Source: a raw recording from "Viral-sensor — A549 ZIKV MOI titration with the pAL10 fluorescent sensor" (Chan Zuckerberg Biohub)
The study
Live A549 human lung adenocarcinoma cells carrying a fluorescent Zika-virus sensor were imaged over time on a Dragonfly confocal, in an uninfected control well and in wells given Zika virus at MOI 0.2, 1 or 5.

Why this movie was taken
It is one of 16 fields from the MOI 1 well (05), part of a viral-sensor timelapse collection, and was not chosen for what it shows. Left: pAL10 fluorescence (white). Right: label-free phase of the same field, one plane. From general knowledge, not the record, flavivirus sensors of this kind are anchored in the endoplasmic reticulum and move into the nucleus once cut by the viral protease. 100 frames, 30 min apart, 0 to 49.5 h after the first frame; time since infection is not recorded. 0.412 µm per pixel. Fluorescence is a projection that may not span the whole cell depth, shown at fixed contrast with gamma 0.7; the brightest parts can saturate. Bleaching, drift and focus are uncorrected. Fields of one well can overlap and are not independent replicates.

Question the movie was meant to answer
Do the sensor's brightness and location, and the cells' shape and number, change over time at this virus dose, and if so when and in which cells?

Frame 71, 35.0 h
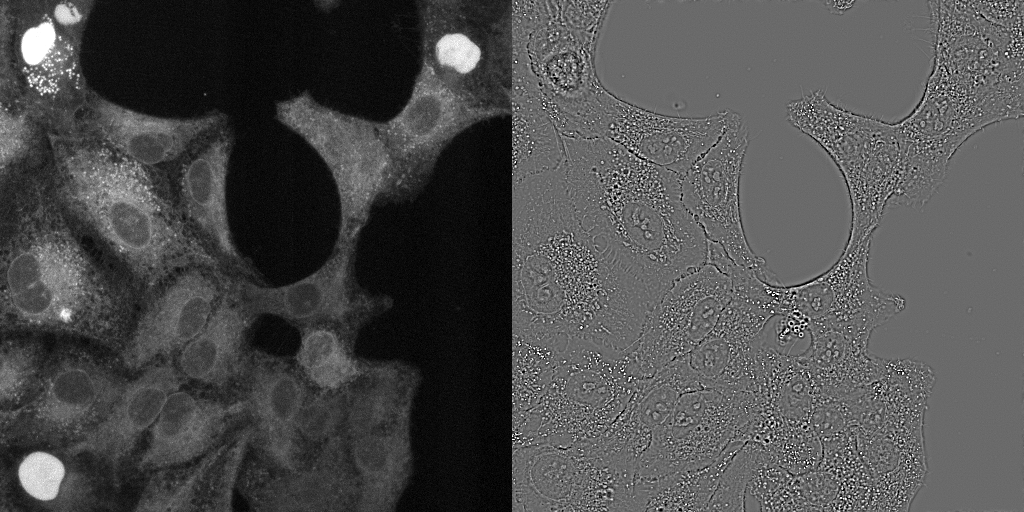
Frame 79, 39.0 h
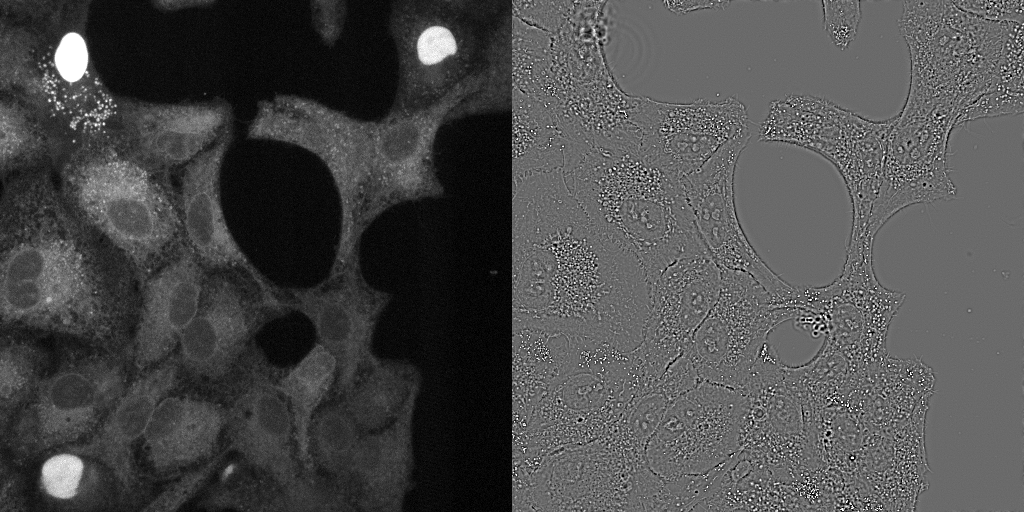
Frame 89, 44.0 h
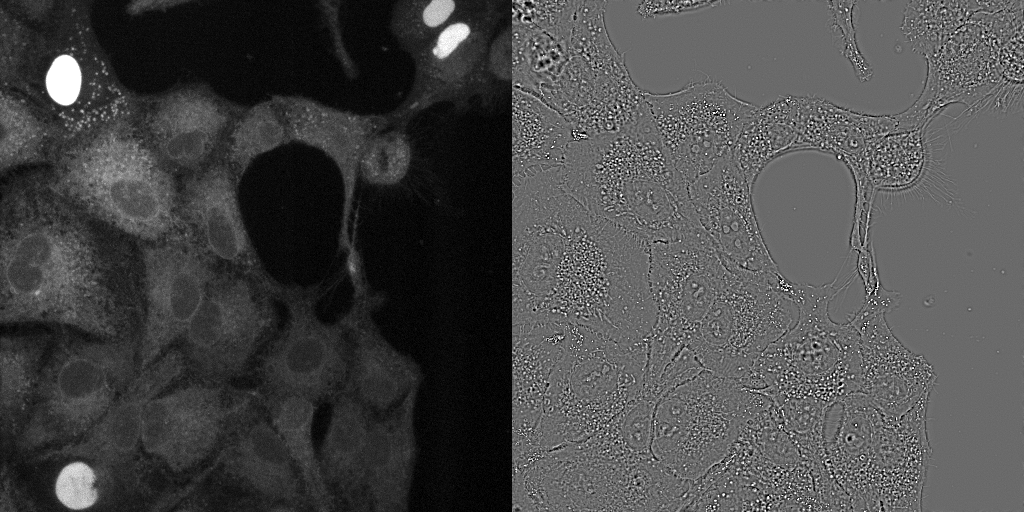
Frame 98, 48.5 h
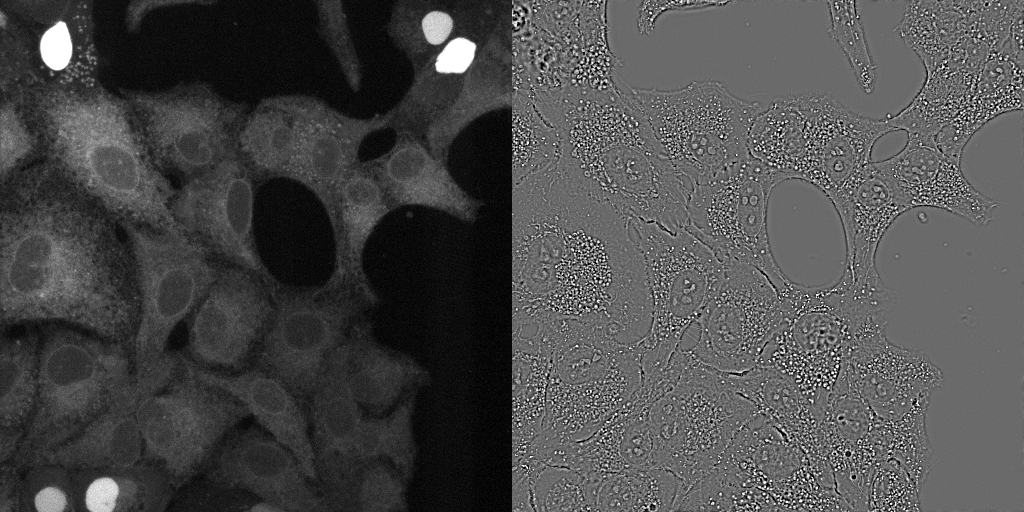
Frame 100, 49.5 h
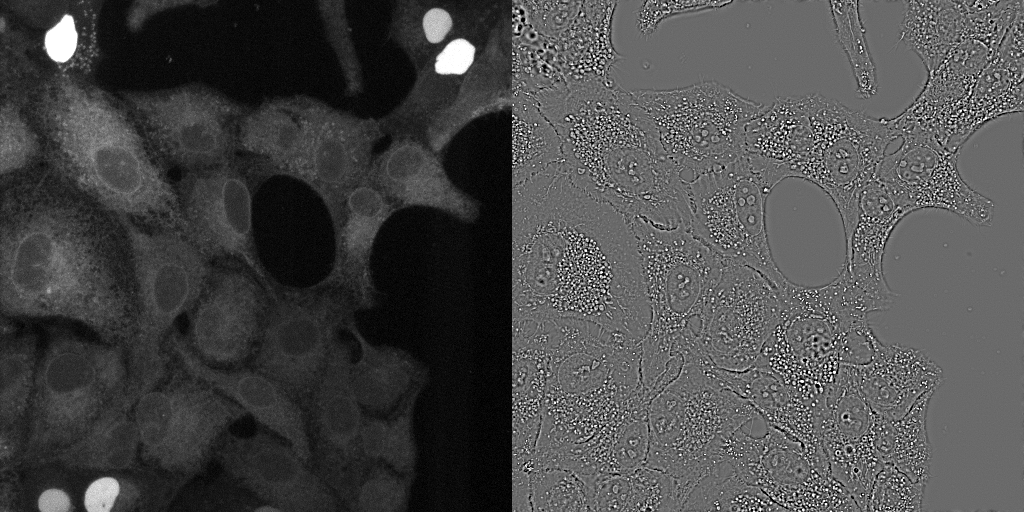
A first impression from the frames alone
Nuclear pAL10 disperses through the mitotic cell and refills both daughter nuclei, so mitosis separates soluble from ER-bound sensor. Frames: both positive cells lose their bright nucleus, fill almost evenly with pAL10 as they divide, and leave two positive daughters each. Dark-nucleus neighbours in mitosis instead keep pAL10 around a dark, ER-free bar. Established: the nuclear envelope opens in mitosis and nuclear proteins are reimported afterwards. Inference: the nuclear signal is soluble, so entry into mitosis could serve as an assay of sensor cleavage. The positive state is inherited, so counting bright nuclei overstates switching events. If these cells are infected, infection at this stage did not stop them dividing.

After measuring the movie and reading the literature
Virus-sensor glow spreads and returns through cell division
In five filmed divisions, cells whose nucleus glowed with a Zika-virus sensor spread the glow evenly as they divided and gathered it again in the daughter nuclei, so counts of glowing nuclei can exceed the number of switching events.

Tests missing first: the cause needs an uncleavable sensor and a viral stain, and this dataset has neither. Cleavage and infection are therefore inferred. The proposed mitotic cleavage assay was tested in part and came out against a simple form.

The Zika sensor is expected to sit on the endoplasmic reticulum (ER) until the viral protease frees a fluorescent part that enters the nucleus. Both bright-nucleus cells named by the first reader lose the nuclear signal, fill evenly, round up and split, and each leaves two bright daughter nuclei. Dark-nucleus neighbours divide with a dark central bar.

I scored the darkest point in the cell centre against the cell body. Five of five nuclear-positive mitoses, in three MOI 1 fields, gave 0.72-0.92. Five of five dark-nucleus mitoses, two uninfected, gave 0.25-0.48. Moving the hand-placed centres kept the groups apart, and no mitotic body was saturated. The fields share one well and may overlap, so these are not independent replicates. In the control movie no bright-nucleus detection lasted beyond three frames.

A projection could blur a thin dark bar, but would have to do so only in positive cells; both groups came from the same kind of image. Saturation affects interphase nuclei, so late brightness sums are approximate. Frames 30 min apart miss exact stages.

The explanation is ordinary: a soluble imported protein mixes when the nuclear envelope opens and is reimported, while ER is cleared from chromosomes. Early daughter recovery was uneven, 46-81% of the mother's signal, and later passed it in two cells; inheritance alone does not explain that excess.

Two findings limit the first reader's assay. Both part-switched MOI 5 cells kept a dark core (0.27 and 0.54) and then gave bright daughters; one cannot be told from a negative. And a dying positive cell spread its signal without leaving daughters, so even filling alone does not mean division.

The counting point stands in this field: of five bright nuclei at the end, four come from two divisions, and cell B entered from the edge already bright. How much this inflates counts across the wells was not measured. That infected cells still divide is likely, not shown.

The record has no paper. The nearest paper opened, a Zika NLS-GFP reporter in A549, proposes mitosis as a use, but the passages read report no dividing positive cells. What is left as new is a small set of observed divisions and contrast values. Lobed or linked daughter nuclei recall abnormal divisions in neural progenitor cultures given Zika virus, but have no matched comparison.

Verdict: a real, repeated observation with a textbook cause and a modest lesson for scoring such sensors.

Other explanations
1. Unrelated cells moving in: frame-by-frame sequences show one cell becoming two; about 0.02.
2. Dying cell leaking its nucleus: real in this dataset. In field 000003, frames 96-100, signal spreads into a shrinking round cell with no daughters; a second likely case is at frame 86. Excluded for A-E by two refilled daughter nuclei, but it defeats even filling alone as a test of division.
3. Dark bar hidden by projection or focus in positive cells: about 0.05, since 5 of 5 positives lack it and 5 of 5 dark-nucleus cells show it in the same kind of image.
4. All-or-none cleavage assay (the first reader's suggestion): contradicted by 2 of 2 part-switched cells, F (0.27) and G (0.54), which kept a dark core and then gave bright daughters. F cannot be told from a negative.
5. New cleavage rather than inheritance brightens daughters: early recovery of 46-81% supports inheritance; the later excess in A and E needs more cleavage, more import or a shape/saturation effect, not separated here.

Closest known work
Nearest, opened in passages: PMC5850402, ZIKV-NLS-GFP, an ER-tethered reporter in A549 filmed live, with nuclear translocation on infection, absent in mock; proposes studying mitosis. Same logic, virus and cell line; the passages found for mitosis, division and daughter report no division of positive cells. Left as new: the observed divisions, two daughters per positive, and the mitotic contrast values. PMC9640912, PMC12336820 and PMC7600424, passages read: GFP-NLS freed from ER by flavivirus or enterovirus protease; no mitosis in the passages returned. PMC5180086 (passages read): ZIKV-exposed neural progenitor cultures filmed dividing, with abnormal mitoses; different cells, no protease sensor. PMC13761373 (abstract only): NLS-GFP time-lapse of nuclear rupture. PMC11203561 (abstract only): coronavirus ER-to-nucleus sensor.

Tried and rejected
Automatic search for vanishing bright nuclei (54 candidates) mostly gave moving nuclei, dying cells and bright cytoplasm; divisions were confirmed by eye, so five is a minimum, not a rate. A plain threshold count picked up bright ER and was dropped. The control reading of 0.11 and the first N/C table in a check had misplaced centres or merged masks and were replaced. One script returned nothing. Abnormal division: C had no nuclei for about 4 h, C and D gave lobed daughters, E and G had a thread between daughters. No matched negative-cell comparison, so not claimed.

